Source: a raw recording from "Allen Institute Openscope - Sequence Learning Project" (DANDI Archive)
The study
Head-fixed mice on a running wheel passively watched three 2 s greyscale natural movie clips (A, B, C) while a two-photon microscope imaged four visual cortical areas at two depths each. Random-order sessions came before and after training with the fixed sequence A-B-C. The project asks whether cortical neurons come to predict a learned sequence, and whether this is common to several areas.

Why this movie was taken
One of many recordings, not chosen for what it shows; a random-order session with 3 earlier training sessions on record, 65 min in. Awake female mouse 688426, 153 days old, Cux2-CreERT2;Camk2a-tTA;Ai93(TITL-GCaMP6f); anteromedial visual cortex (AM), 171 µm deep. GCaMP6f in upper-layer excitatory neurons brightens when a cell fires. Left: fluorescence, fixed contrast. Right: dF/F against each pixel's median in this clip, 0% black to +36% white; flickering speckle is noise. 142 frames, 0-59.32 s, about 0.42 s apart (4 raw frames averaged), so brief events are blurred; single plane, smoothed, motion-corrected, 1.17 µm/pixel. Onsets (s): C -1.2; grey 0.8; B 2.8-6.8; C 8.8-12.8; grey 14.8-18.8; B 20.8; A 22.8, 24.8; B 26.8; A 28.8, 30.8; B 32.8; C 34.8; grey 36.8; A 38.8, 40.8; C 42.8; B 44.8; grey 46.8, 48.8; C 50.9; B 52.9; grey 54.9-58.9. Running was recorded: about 0-6 s and 15-30 s, otherwise near zero.

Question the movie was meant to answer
Which cells, if any, change in fluorescence, when, and is there any relation to clips, grey screen or running?

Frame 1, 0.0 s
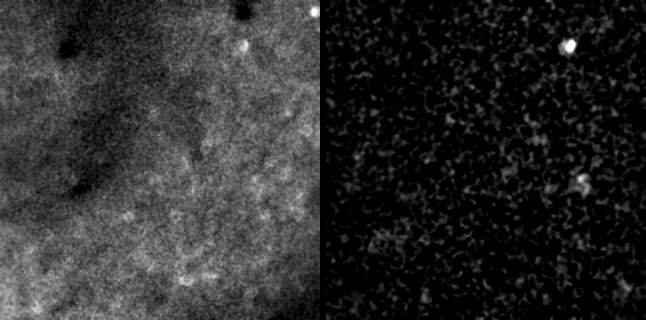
This is a thin optical plane through layer 2/3 of AM, a higher visual area, where Cux2-lineage excitatory neurons carry GCaMP6f. Spikes open voltage-gated calcium channels, and calcium binding brightens the sensor within tens to hundreds of milliseconds; the signal then decays over roughly a second or less after a short burst, so each frame reports recent firing rather than single spikes. The grainy glow between somata is neuropil, the mixed signal of dendrites and axons, and the dark patches and broad dark band are probably blood vessels, or shadows of vessels nearer the surface, which hold no sensor. The experiment asks whether these cells follow the clips, their learned order, or the animal's state, since running itself can raise visual cortical activity.

Now the mouse is running and clip C is in its second half. Activity is sparse: one compact soma near the dark vessel at the upper margin is well above its median, and a weaker, patchy soma-sized rise lies deeper in the tissue, probably a second neuron with nearby processes. The very bright corner body shows no matching dF/F rise, so it is bright at baseline rather than newly active. With C and running overlapping, neither can yet be credited.

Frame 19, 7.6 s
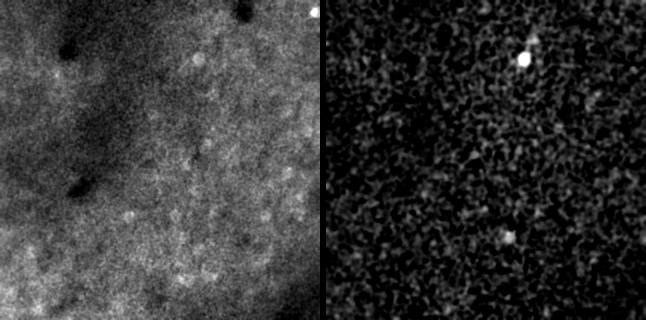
AM neurons fire mostly one after another in brief bursts, with some loose overlap, rather than as one population. The cell beside the upper vessel is quiet by 0.8 s, then fires more weakly at 3.8-4.2 s in mid-B, so it is not exclusive to C. In grey, a left-edge soma fires at 1.3 s and a central one at 2.1-2.5 s, so spiking continues without a clip, perhaps from recurrent input. As B begins at 2.8 s with the mouse running, two cells toward the lower right fire, one until about 3.8 s, and at 4.2 s a right-hand cell and two fainter ones are active with the vessel cell.

From 5.9 to 6.7 s, across the end of running, no soma stands out. One lower-central soma fires at similar points in two B presentations: alone at 5.5 s, 0.7 s into the second, and now, 0.8 s into the third with the mouse still. It was silent in the first B, so this is at most an unreliable response. An upper soma below the vessel, rising since 7.2 s, is now the strongest; it was faintly active in grey at 1.3 s. The diffuse signal is about 3% up while tissue structure is unchanged, so shared neuropil activity is likelier than focus drift.

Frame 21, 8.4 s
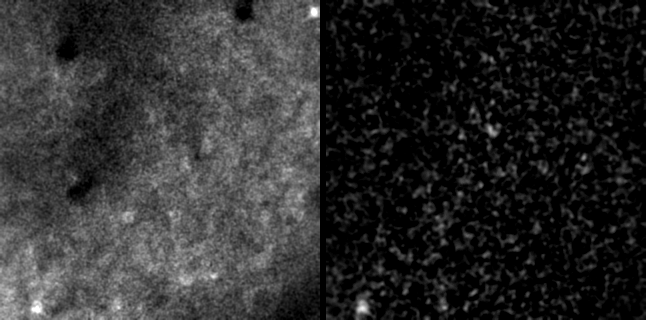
The cells active at 7.6 s drop out within a few hundred milliseconds and others take their place, so firing passes between scattered neurons during this third B with the mouse stationary. The strong cell below the upper vessel falls from about 54% above its median to 10% at 8.0 s, a fast fall even for GCaMP6f. The lower-central neuron instead brightens further at 8.0 s, then is almost gone by 8.4 s. The central soma that fired in grey at 2.1 s rises at 8.0 s and holds, while one near the lower left corner is now clearly active.

The cells may prefer different moments of B, but at 6.3 s, nearly the same point in the previous B, no soma stood out, although the lower-central cell had fired slightly earlier in that clip. Variable responses, the end of running or spontaneous firing could explain the mismatch. The tissue structure away from the active cells is unchanged and the diffuse signal has fallen, so these losses and gains most likely reflect the neurons rather than a change of focus.

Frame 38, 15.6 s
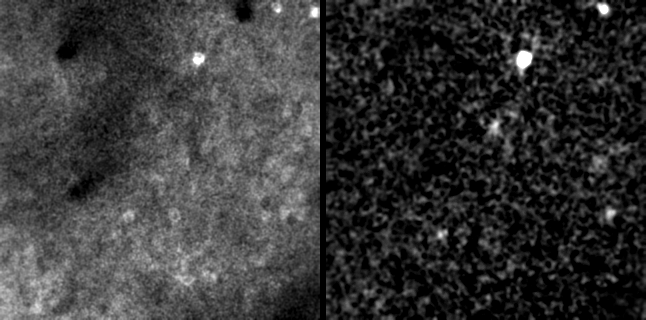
Several neurons now fire together just as two things change: grey replaced C 0.8 s ago and running resumed at about 15 s. Weak rises had begun by 15.1 s. The upper soma that flared in B at 7.6 s now flares far more strongly, to about double its median, with another soma near the upper corner, while the central cell active around 8.0 s, a right-hand one and a few others rise more weakly. The neuropil is about 3% up, without a change in tissue structure. An offset response to C or a state change could drive this. Running does not simply excite AM: in other mouse data its average effect there is often negative during stimuli and mixed without them [PMC8967903].

While the mouse was still, the three C clips recruited different cells. At 9.3 s, 0.5 s into the first, three scattered somata fired together: one at the lower left, one at the top edge and one central. In the second, the cell beside the upper vessel fired strongly at 11.8-12.2 s, 1.0-1.4 s after onset, much as it did 1.2 s into the C at 0.0 s; it was silent in the first and third. In the third, one lower-left soma fired at 13.9 s. Nothing here yet shows reliable locking to C.

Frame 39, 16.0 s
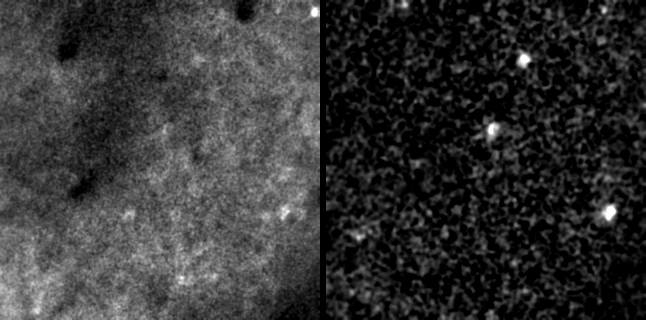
The neurons that came on together after grey onset and the return to running now separate: some stop while others fire more. The strongest upper soma falls from about double its median to roughly 40% above it within 0.4 s, as expected if its burst has ended and GCaMP6f is releasing calcium. The soma near the upper corner fades in parallel. Meanwhile the central soma strengthens, and one near the right edge, only modestly raised before, is now among the brightest. Both have probably fired further spikes, so the group is staggered rather than synchronous.

The diffuse rise persists at about 2.5%, slightly below its level at 15.6 s, and the tissue structure away from the active cells has not changed, so it probably reflects shared neuropil activity that decays more slowly than the strongest soma. At 1.2 s into grey and about 1 s into running, the two causes remain inseparable.

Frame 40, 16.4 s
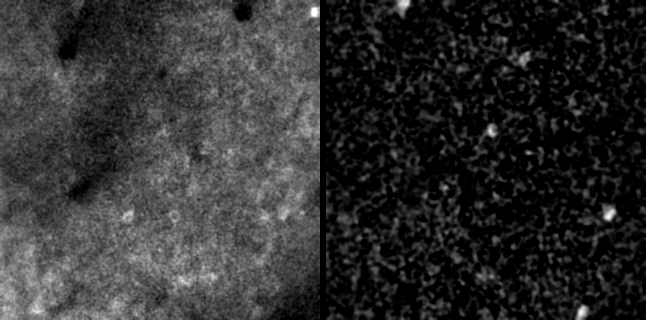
The burst of firing is moving on to new cells: the three neurons that dominated at 16.0 s are all dimming, while two others rise at opposite margins of the field. The upper soma has lost most of its remaining signal. The central and right-hand cells are lower than at 16.0 s, as expected if firing slows and calcium is pumped out of the cytoplasm. The central cell's crescent shape fits sensor in cytoplasm around a darker nucleus. A soma at the top edge over the dark band, only faint before, is now strong, and one at the bottom edge appears without clear earlier signal. The top-edge cell also fired in the earlier grey at 1.7-2.5 s, again with the mouse running.

The tissue structure is steady, so these changes are most likely real shifts in firing. With grey and running both continuing, this turnover suggests staggered recruitment rather than sustained drive to one set, but it does not separate the two causes.

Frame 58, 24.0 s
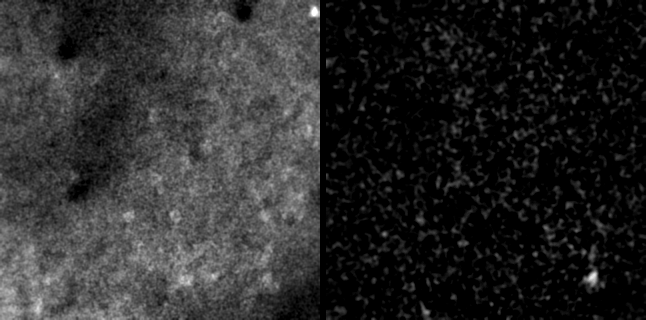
AM passes through single-cell bursts to near quiet during grey with the mouse still running, so running alone does not hold these neurons active. The right-hand cell fires again and peaks at 16.8-17.2 s, at over 70% above its median, and is gone by 18.1 s. A lower-right soma fires at 18.5 s, then a lower one, bright at baseline, fires strongly at 19.4 s; only weak traces remain by 20.2 s.

B begins at 20.8 s. By 21.0 s two cells jump by about 40% of baseline: an upper soma and one at the margin of the dark band. By 21.5 s the dark-band cell is fading, the upper one stays bright, and the upper cell from 15.6 s, a left-edge cell, a top-edge cell and a lower soma are weakly raised. Running is unchanged, so a response to B onset after grey is plausible.

The central cell fires at 22.3 s, late in B, and the right-hand cell fires strongly at 23.1 s, 0.3 s into A. At 24.0 s, 1.2 s into A, a lower-right soma is active. It also fired during grey and the first B, so it is not A-specific.

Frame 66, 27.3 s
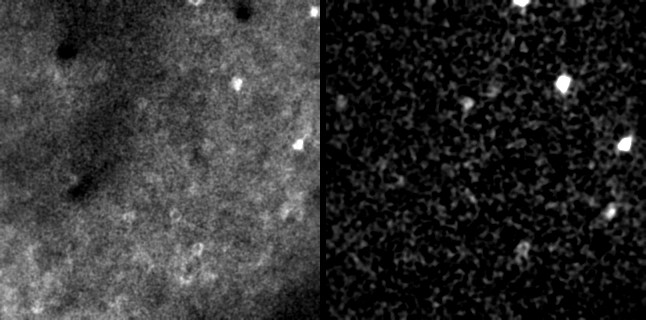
Two AM neurons that fired just after the last B began fire again as clip A gives way to B, with running continuing. The lower-right soma's signal fades through 24.8 s, and AM is almost silent through most of the second A until that same soma fires again at 26.5 s, just before A ends. Neither A nor running sustains this population.

At 26.9 s, about 0.1 s after B onset, the upper soma and the dark-band cell of 21.0 s rise together, with a right-edge cell and a fainter central one; frame averaging leaves room for a visual latency. By 27.3 s the upper soma is about 80% above its median and the right-edge cell about 75%, joined by a top-edge soma, the right-hand cell and a faint ring-shaped lower one. Such jumps within 0.4 s fit bursts of spikes filling the somata with calcium. The faint central cell has already faded.

The earlier B followed grey and this one follows A, so a return from grey is not required. Recurrence of the same pair at the same moment of B strengthens a link to the clip's opening content, more than the mere presence of a group would, although two presentations remain few.

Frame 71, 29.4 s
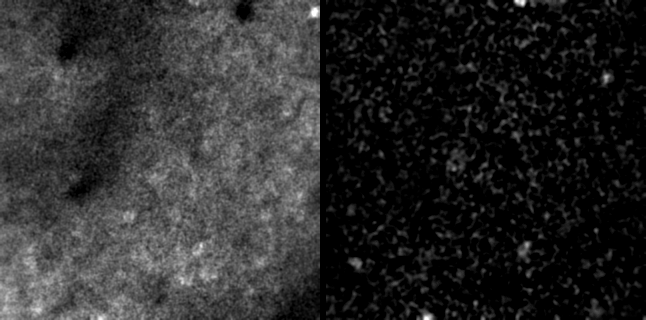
The group recruited at B onset stops firing well before B ends, so this activity is a brief burst near the clip's start. By 27.8 s the upper soma has almost lost its signal, and the dark-band and right-hand cells are gone, while the right-edge and top-edge cells outlast them, probably through a few later spikes. Only the top-edge cell keeps a weak trace at 28.2 s, and isolated weak central cells appear through the rest of B as running slows. Transient drive followed by inhibition or adaptation could produce this, as could content found only in B's opening moments.

A begins at 28.8 s. By 29.4 s, top-edge and bottom-edge somata are clearly raised, with weaker upper-right and lower-left ones. The top-edge cell also fired with B and in C at 9.3 s, so it is not A-specific; the bottom-edge cell has not been seen active before. A lower ring-shaped soma is weakly raised at 29.0 and 29.4 s, as it was at 27.3 s. The surrounding tissue looks unchanged, so this is probably weak firing rather than a depth shift.

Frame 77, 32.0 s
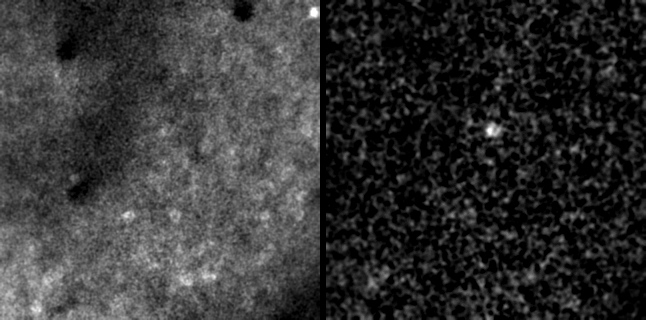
AM falls almost silent through the second half of A as running stops, then individual neurons fire in turn during the next A. The group at 29.4 s is mostly gone by 29.9 s, when a different cell, beside the vessel above the dark band, is weakly raised for a single moment. The tissue structure is steady across this loss, so it probably reflects the end of firing.

The quiet begins before or around the end of running, so losing locomotor drive is not clearly its cause. At 31.1 s, 0.3 s into the repeated A, the lower soma that fired in grey at 19.4 s fires another strong burst with the mouse now still. Its signal has roughly halved by 31.6 s, when its immediate neighbour also looks raised, and is nearly gone by 32.0 s. The central cell that has fired several times before, in grey and in B, then rises instead. Firing therefore needs no running. The same moments of the earlier A clips showed other cells or almost none, so these bursts are not reliable A responses. A diffuse rise of about 2.5% at 32.0 s comes without structural change, so it is probably neuropil activity.

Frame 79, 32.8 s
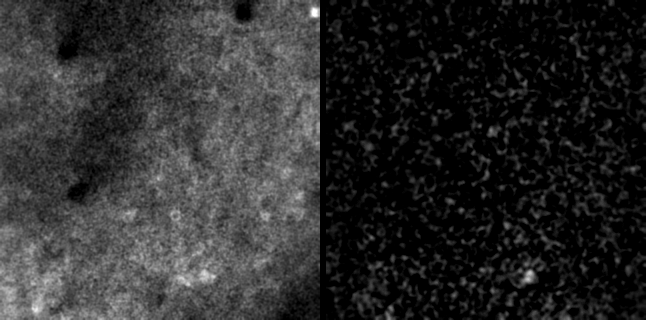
Firing in AM passes from one neuron to another as A ends, with the mouse still. The central cell holds its signal at 32.4 s, so it probably fired more spikes after 32.0 s. Its signal forms a compact ring with a darker centre, as expected for sensor in the cytoplasm around a nucleus. By 32.8 s only a faint trace remains, a steep fall that suggests the burst ended soon after its peak.

A lower soma is now moderately raised. It is the immediate neighbour of the cell that fired at 31.1 s, which stays at baseline, and the surrounding structure is unchanged, so this is probably its own firing. The faint diffuse rise of 32.0 s has also faded.

B begins at about this moment, leaving little time for a visual response to reach AM and raise GCaMP6f. The lower cell's signal therefore more likely reflects late-A or spontaneous firing, and whether B onset recruits a group without running remains untested here.

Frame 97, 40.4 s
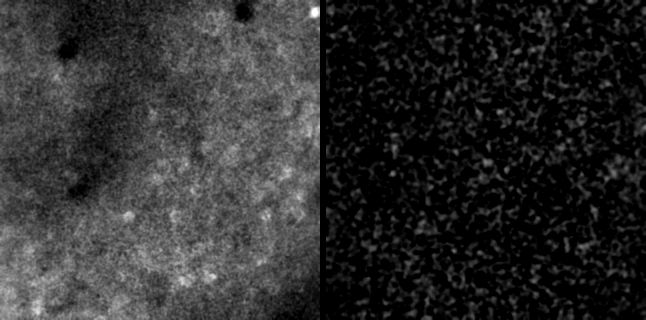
With the mouse still, B onset recruits a different pair of cells from the one seen during running. At 33.2 s, 0.4 s into B, the lower soma of 32.8 s strengthens to about 45% above its median and the upper soma of 15.6 s rises and holds to 33.7 s. The upper and dark-band cells that fired at both B onsets during running stay at baseline, so their response is not reliable; running could gate it. The central soma fires at 34.1 s.

At 35.3 s, 0.5 s into C, the lower soma fires more strongly and holds at 35.8 s while its immediate neighbour barely changes, which a focus shift would not produce. Because it was active before C, it is not C-specific. It is near baseline by 36.2 s, as expected once calcium is cleared.

Just after C gives way to grey, the right-hand cell and one at the lower left fire strongly together at 37.0 s. Both were also active after C gave way to grey at 14.8 s, so an offset response is possible, though the right-hand cell has fired at other clip changes too. A right-edge cell stays weakly raised to 38.3 s, and a thin right-edge process lights at 38.7 s. During A only one modest rise appears, at 40.0 s, and by 40.4 s AM is silent.

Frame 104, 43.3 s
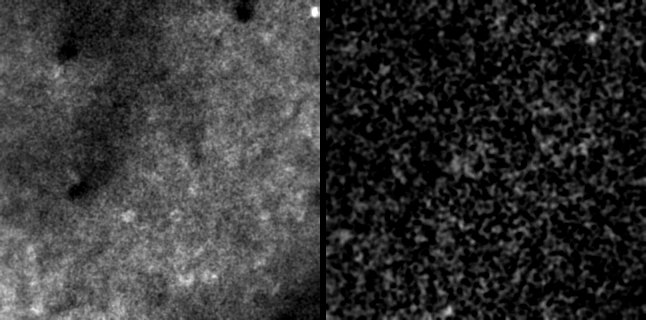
AM breaks a near-silent spell with a brief, scattered group event in mid-clip, while the mouse stays still. A left-edge soma fires alone at 41.2 s, 0.4 s into the repeated A. At 41.7 s one lower soma flares to about 40% above its median with a near neighbour, and both hold at 42.1 s while central, right-edge and bottom-edge cells and the left-hand neighbourhood of the flare are raised more moderately. Several cells can therefore be active together without running or a recent clip change, so grouping alone does not mark B onset or locomotion. The same moments of earlier A clips showed one different cell or almost none, so this looks more like spontaneous firing, perhaps with shared input, than a reliable A response.

By 42.5 s only the right-edge cell of 37.4-38.3 s remains clearly raised, with a weaker bottom-edge one. The loss is shared by cells in different places while quiet tissue keeps its structure, so firing has probably stopped. C begins at 42.8 s, and by 43.3 s an upper-right soma is moderately raised, with a weaker bottom-edge one and a diffuse increase of about 2.5%. The lower cell that fired at this point in the last C stays quiet.

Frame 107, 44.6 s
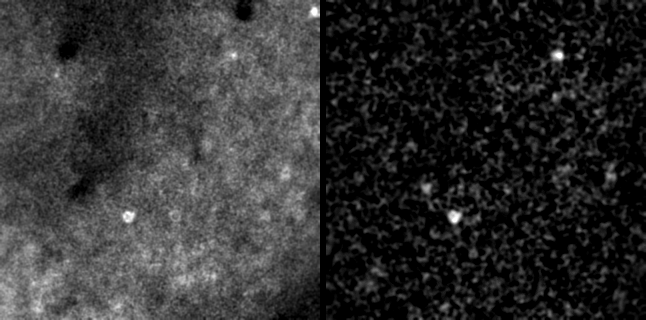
Firing in AM passes between scattered neurons through the second half of C while the mouse stays still, and this time several of them sustain it. At 43.8 s the bottom-edge soma strengthens, while the upper-right soma of 43.3 s fades and a different cell below it flares briefly. By 44.2 s both have gone quiet, and a ring-like lower soma, a central one, an upper one and a left-edge one are bright instead.

The central and left-edge signals vanish by 44.6 s, suggesting short bursts. The lower soma holds at about 30% above its median and the upper one brightens slightly, while a fainter cell just above the lower soma also persists, so all three probably kept firing. The lower soma was already sharply outlined at 43.8 s without a dF/F rise, so a depth shift does not explain its jump.

At a similar late point in the previous C, 36.6 s, only a weak right-edge cell was raised, so this again gives no repeatable C response. These cells fired before B onset at 44.8 s; anticipation cannot be inferred from one random-order transition.

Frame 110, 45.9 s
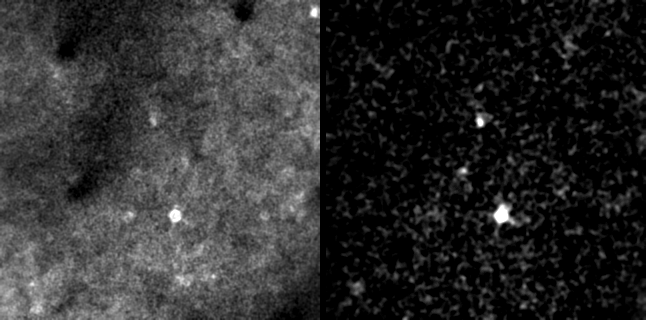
AM gives at most a trace of the response seen after B began at 20.8 and 26.8 s. At 45.0 s, 0.2 s into this B, the dark-band cell that fired at both those onsets rises weakly, to about 19% above its median, but its upper partner stays silent and no group forms. The mouse is still now, whereas it was running then, and the preceding clip also differs, so state or context could set how strongly the cells respond. Early firing by one cell in three B presentations, under different preceding images, is suggestive of a clip response, but it failed in others.

Otherwise firing passes between single cells. The upper soma from late C is dark by 45.0 s and the lower one fades over about 0.8 s, consistent with calcium clearance after their bursts end. A lower-left soma flares alone at 45.4 s and is nearly gone by 45.9 s. The lower soma's ring-like neighbour then fires very strongly, with a moderate central cell and a weaker one between them. That neighbour was already outlined at 45.0 s without a dF/F rise, so focus alone does not explain its jump. A faint extension beside it is probably a proximal dendrite or nearby neuropil.

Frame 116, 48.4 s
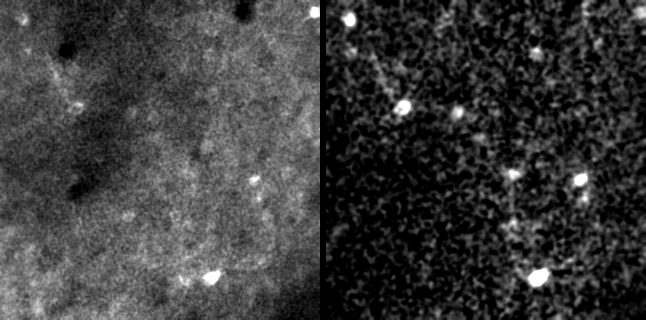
AM falls silent after B, then the most widespread event so far strikes in mid-grey with the mouse still. The ring-like neighbour's burst has almost cleared by 46.3 s, a lower-right soma rises modestly, and one near the bottom edge fires at 46.7 s. No soma stands out from 47.1 to 48.0 s, so this grey onset evokes no group response. That weakens a general grey-onset explanation for the 15.6 s event, although C preceded that one and running was resuming.

At 48.4 s, 1.6 s into grey, at least ten somata come on in the same frame, more than chance overlap of their own firing would give. They include the lower soma that fired at 19.4 and 31.1 s, a right-hand cell, two at the upper left and several central ones, and the diffuse signal rises by over 4%. Neither a clip nor running is needed, so shared recurrent input or a brief arousal change is plausible. A thin process lit beside an upper-left soma is probably its dendrite, filled with calcium during the burst. The tissue structure changes by no more than a few per cent, so slight movement may contribute to the diffuse rise but hardly to so many strong, compact rises.

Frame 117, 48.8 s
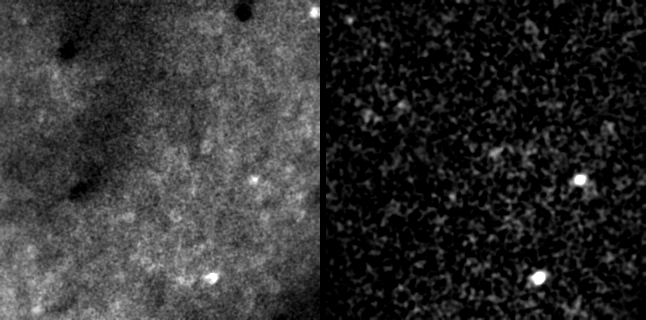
The scattered group that fired in mid-grey ends within about 0.4 s, leaving two neurons strongly active while the screen stays grey and the mouse still. The lower soma holds nearly all its signal; its patch looks smaller because its immediate neighbour, which had added to it, has dimmed. The right-hand soma also holds its dF/F signal, as expected if both fired a few more spikes. The upper-left soma is down to a trace and most of the central cells have gone, while one central soma that was quiet at 48.4 s is now weakly raised. Like the B-onset group at 26.9-28.2 s, this one starts nearly together but ends cell by cell, which fits brief shared input followed by different burst lengths.

The process beside the upper-left soma disappears with it, as does a fainter one below a central cell. Thin dendrites clear calcium quickly, so this fits the end of the somatic burst, and the accompanying fall in diffuse signal fits the end of activity shared by the neuropil. The two persistent cells show that the plane was not lost.

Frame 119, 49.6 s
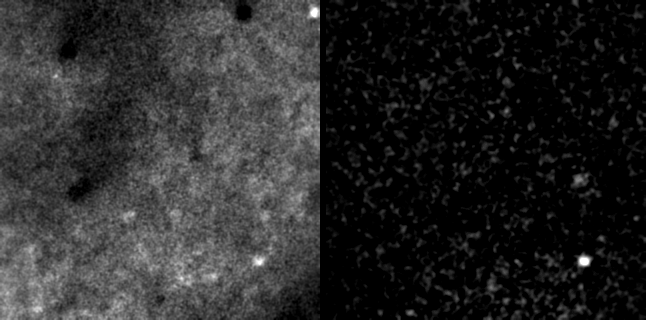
Firing in AM narrows to one new neuron as the remains of the mid-grey group shut off, with the mouse still and the screen grey for 2.8 s. The lower soma's dF/F signal is almost gone by 49.2 s although it and its baseline-bright neighbours remain outlined, so its loss reflects the end of its burst and fast calcium clearance. The right-hand soma falls steeply at the same time and keeps a weak trace at 49.6 s. The weak central cell that rose at 48.8 s is still raised at 49.2 s, then fades.

A lower-right soma rises modestly at 49.2 s as a crescent around a darker centre, then becomes strongly bright by 49.6 s, so it probably fired a burst of its own after the group event. The tissue structure is steady, so a focus change does not explain so strong a single-cell rise. With no clip change or running, spontaneous recurrent drive is the likeliest source.

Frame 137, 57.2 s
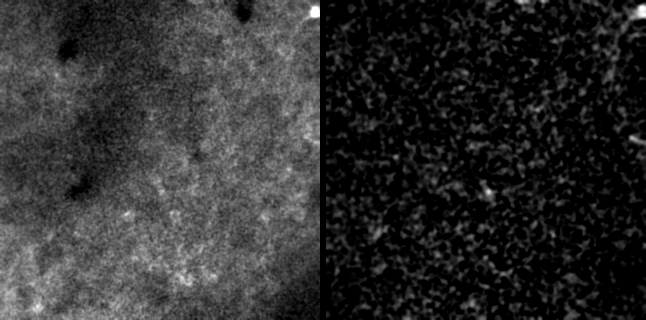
AM stays sparse, with single neurons firing in turn while the mouse is still. By 50.1 s the lower-right soma is dark. A bottom-edge soma, active from 50.5 s, is strongly bright at 50.9 s with a weaker cell beside the dark band. C is only just starting, so both probably fired during late grey. An upper-right soma is modestly raised at 52.2 s, 1.3 s into C.

At 53.0 s, 0.1 s into B, a cell below the dark band is raised, but neither of the two cells that fired at B onsets during running responds. This second recent stationary B without that pair further weakens a general B response, though running may gate it. At 53.9 s, 1.0 s into B, the cell beside the upper vessel fires again. All its clear bursts have come 1.0-1.4 s into a clip, in B and C and not in grey or A, but most presentations left it silent.

Grey from 54.9 s is almost quiet. At 57.2 s a small central soma is weakly raised, and the bright corner body brightens together with a thin process leading from it and a separate right-edge process. The tissue structure does not change, so calcium entry is more likely than movement, and the corner body is probably a neuron.

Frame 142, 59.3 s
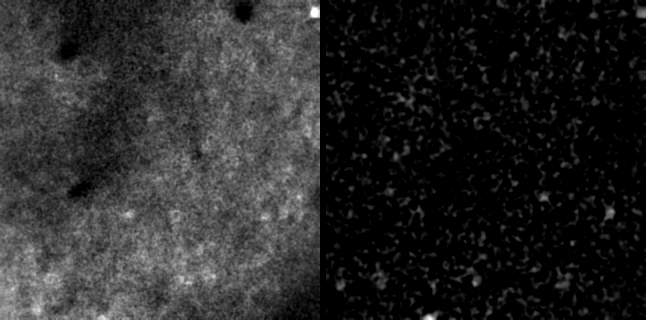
AM ends the clip as it began, with scattered neurons firing in turn, while the mouse is still and the screen has been grey since 54.9 s. The weak central signal of 57.2 s is gone by 57.6 s. The central cell that has fired throughout the minute fires strongly at 58.1 s and holds at 58.5 s; by 58.9 s it is dark and a separate cell nearby is moderately raised. That one is gone by 59.3 s, leaving a bottom-edge soma that came on at 58.9 s and a weaker right-hand one. The bottom-edge cell also fired in A at 29.4 s. With no clip or running, ongoing recurrent input is the likeliest drive.

The corner body is brighter still at 57.6 s, halves or more by 58.1 s and is at baseline by 58.5 s, with its process brightening and fading alongside. That rise and decay over about a second fits a calcium transient in a neuron bright at baseline.

Across this minute, individual cells clearly fire, but no response repeats on every presentation of a clip, grey or running period. The strongest lead is a pair of cells that fired at two B onsets during running; it remains suggestive only.

